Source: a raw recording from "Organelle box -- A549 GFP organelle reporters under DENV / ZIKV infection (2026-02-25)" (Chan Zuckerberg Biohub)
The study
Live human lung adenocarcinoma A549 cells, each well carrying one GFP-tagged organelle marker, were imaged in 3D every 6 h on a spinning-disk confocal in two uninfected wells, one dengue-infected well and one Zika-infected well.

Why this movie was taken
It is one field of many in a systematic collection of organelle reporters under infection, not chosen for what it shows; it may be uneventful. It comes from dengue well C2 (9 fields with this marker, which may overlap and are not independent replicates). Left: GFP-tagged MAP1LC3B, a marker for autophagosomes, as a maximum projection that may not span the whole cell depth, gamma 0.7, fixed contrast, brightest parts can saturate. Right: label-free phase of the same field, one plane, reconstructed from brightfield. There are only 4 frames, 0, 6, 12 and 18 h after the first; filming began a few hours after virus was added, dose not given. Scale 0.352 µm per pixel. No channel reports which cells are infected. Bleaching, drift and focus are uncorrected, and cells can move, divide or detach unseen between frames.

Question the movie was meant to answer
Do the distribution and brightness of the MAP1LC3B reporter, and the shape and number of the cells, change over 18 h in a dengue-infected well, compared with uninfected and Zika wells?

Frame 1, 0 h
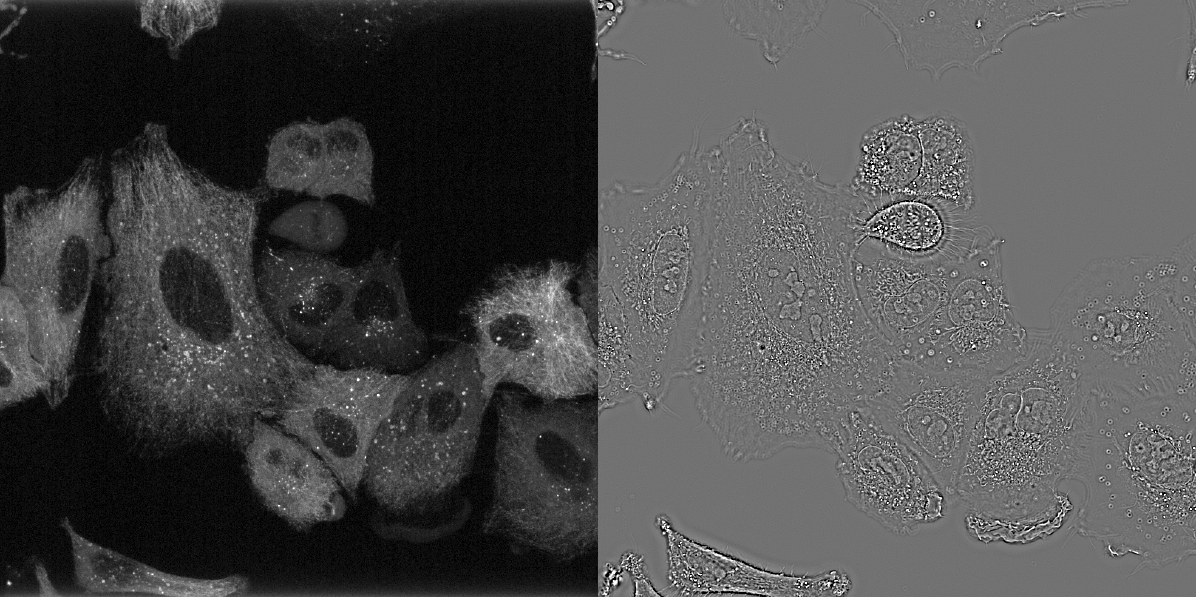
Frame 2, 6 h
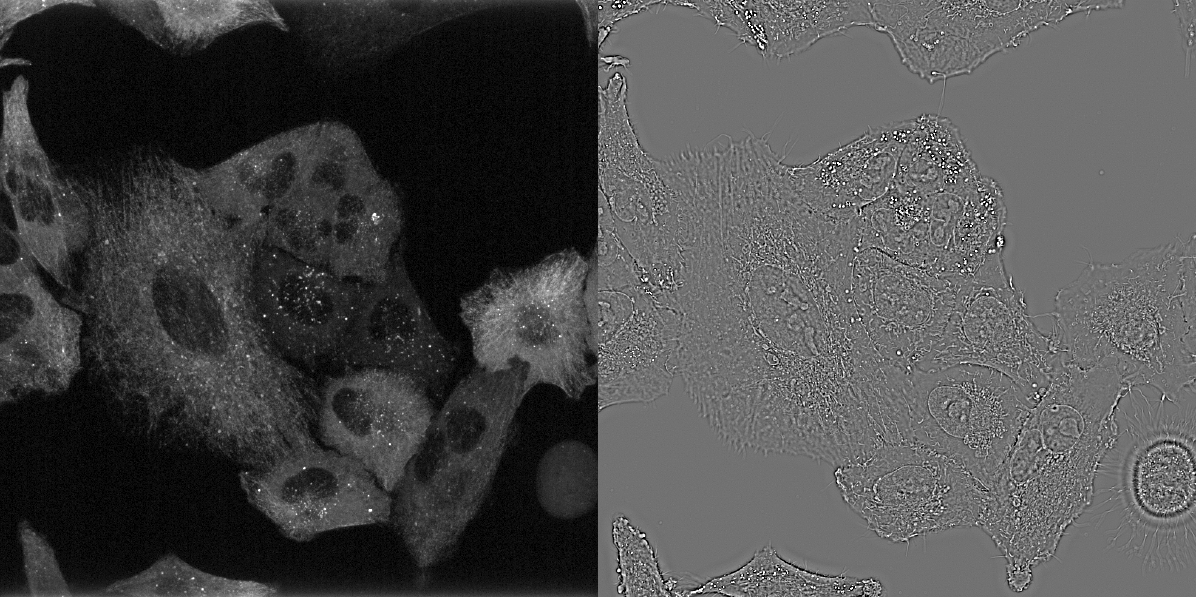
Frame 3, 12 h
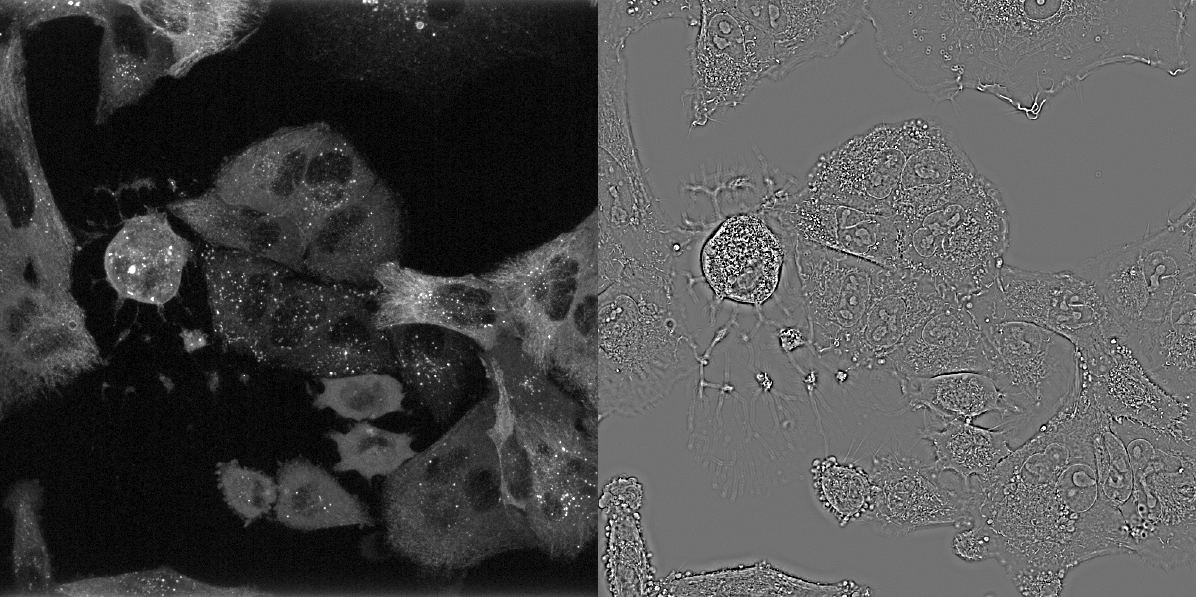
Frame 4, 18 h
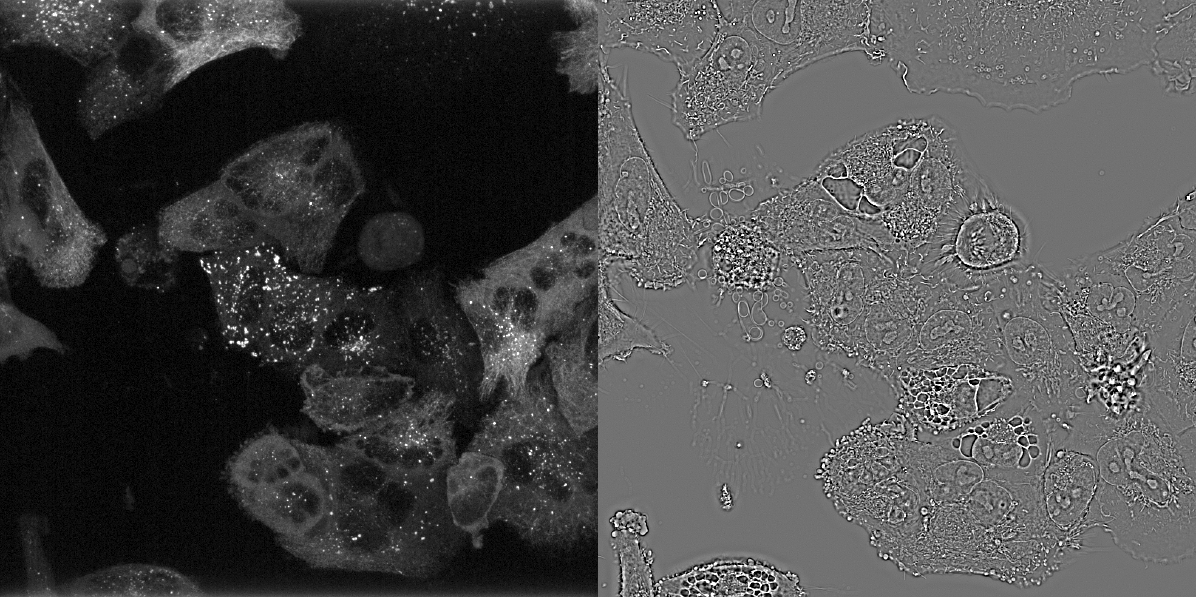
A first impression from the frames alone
Several cells acquire large vacuoles in one 6 h interval, in at least two forms. At 18 h, phase shows a few large angular clear compartments in the upper cluster, and packed foam-like vacuoles in the cells where the small pair lay, in a bright LC3B cell near the right edge and in a cell at the bottom edge. None was obvious at 12 h where the same area is in view. The larger ones are dark for LC3B without clear rims, so they are unlikely to be autophagosomes. Swollen ER, endosomes and macropinosomes remain open. Vacuolation of separate cells in the same window suggests a shared trigger such as a stage of infection or a medium change. The two forms may be two mechanisms or an early and a late stage of one. Earlier comparison found similar vacuoles in the other dengue field and the Zika field, but not in the three uninfected fields.

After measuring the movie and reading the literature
Large vacuoles fill dengue-well cells within hours
Between 12 and 18 hours of filming, four of about 24 lung cells in one view of a dengue-infected well filled with large clear compartments; such cells also appeared in a second dengue view and a Zika view but in none of three uninfected views, which resembles a known effect of Zika virus, though no one tested which cells were infected.

What was not tested comes first: no channel shows infection, no ER or endosome marker was available, and each virus has one well. Cause and organelle are therefore inferred.

What is seen: at 18 h, 4 of about 24 cells in this dengue-well field contain large clear compartments that were not visible there at 12 h. One upper-cluster cell has angular ones, the two cells where a small pair lay have foam or a wreath of polygons, and a bottom-edge cell has foam. LC3B signal inside five outlined compartments is about half that of surrounding cytoplasm, without a bright rim. In real gaps between cells the signal drops to 0.008-0.014, against 0.026-0.047 at the darkest points of six compartments. So these are not open gaps, and probably not autophagosomes.

The fifth example fails. The right-edge clump has no rims and resembles clumps in uninfected fields.

The phenotype recurs in the second dengue field (1 of roughly 35 cells at 18 h, and one nucleus-wrapping case at 12 h) and in the Zika field (3 of roughly 45), and in none of about 105 cells of three uninfected fields, where one cell has a lone round vacuole. Shuffled, label-masked quadrants gave 8 of 12 infected-well tiles and 0 of 12 uninfected tiles, but I had seen the fields before and some cells span tiles. By field this is 3 of 3 against 0 of 3, p = 1/20 at best. The automatic count points the same way at one setting (20, 7, 8 v 0, 0, 1) but includes debris, misses the largest compartments and loses the separation at a stricter one.

Could the imaging have made it? Phase is one reconstructed plane and GFP a maximum projection. Matching LC3B holes argue against a phase artefact for the large compartments, less so for the fine foam of one pair cell. Projection can hide shallow clefts and dilute contrast; 6 h sampling hides the order of events and the pair's descent.

The best explanation is infection-associated ER dilation (about 55%). Macropinosomes or endosomes are the main rival, then a well effect. Two mechanisms are unnecessary, since foam and a large compartment share one cell, but this is not proof. A synchronous trigger is not supported.

No paper accompanies the data. The nearest opened papers are Zika vacuolation in myoblasts and dengue vacuolation in monocytes. What may be new is the phenotype in live A549 cells from a dengue well. Blind scoring of the archive's NCLN (ER) wells would test it most cheaply.

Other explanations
1. Macropinosome or endosome/lysosome vacuoles, about 25%. For: clear, LC3B-poor; drug-induced methuosis vacuoles occur in A549 (abstract only, PMC9267113). Against: only the nuclear wrapping, which is weak. Test: dextran, LAMP1, NCLN; cannot be run here.
2. Well-specific stress unrelated to virus, about 20%. For: one well per virus; one lone vacuole in an uninfected cell. Against: two infected wells show it, two uninfected wells do not.
3. Gaps between cells, under 5% for the compartments measured. Against: GFP minima 0.026-0.047 v 0.008-0.014 in real gaps; partial-depth clefts are not excluded by a projection.
4. Phase reconstruction or focus artefact, under 3% for the foam and angular compartments: LC3B holes match the large ones and neighbours in the same plane look normal. The foam of the upper pair cell has few matching holes. This rival, or debris, explains the right-edge case.
5. Enlarged autophagosomes, under 5%: no bright rim, though a non-lipidated or quenched reporter is not excluded.
Two forms as two mechanisms: undecided. Foam and a large compartment coexist in 1 cell (and small with large polygons in its neighbour), which makes a continuum simpler, but 6 h spacing cannot order them.

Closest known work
Nearest opened: PMC7508361, Zika in human myoblasts, strong vacuolization with ER changes by EM, paraptosis-like. Same phenotype class; different virus, cell and method.
PMC8121593 (opened): dengue vacuolates blood monocytes (82.5% v 24.1% mock at 24 h), TNF-linked. Same virus; differs in cell type, likely mechanism and fixed stain.
PMC6971992 (review, opened): Zika ER-derived vacuoles, time-lapse and EM. PMC9555206 (opened): Zika vacuoles in neural progenitors; cites Monel 2017 in HeLa, fibroblasts, astrocytes.
PMC5470047 (Monel 2017): tried, not in the open collection; known only through citing papers.
PMC9640912 (opened): live dengue imaging in U2OS with ER expansion; no vacuole passage returned.
PMC7290589 (opened): Zika in A549; 'vacuol' matched only a reference title.
PMC4823927, PMC3366941 (abstracts only): dengue ER stress and ER rearrangement.
PMC9267113 (abstract only): methuosis in A549 with a drug.
Left as possibly new: the phenotype in live A549 from a dengue well, with LC3B absent from the compartments.

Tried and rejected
Closed-ridge and connected-net detectors missed obvious vacuoles, so their near-zero counts are not evidence of absence. Seeded region growing leaked; hand outlines replaced it. Strict watershed setting does not separate conditions. Right-edge cell rejected as debris-like. Single synchronous trigger rejected as stated (DENV_5 at 12 h). DENV_8, DENV_2, ZIKV_3 and uninfected1_6 not opened (limit of five).

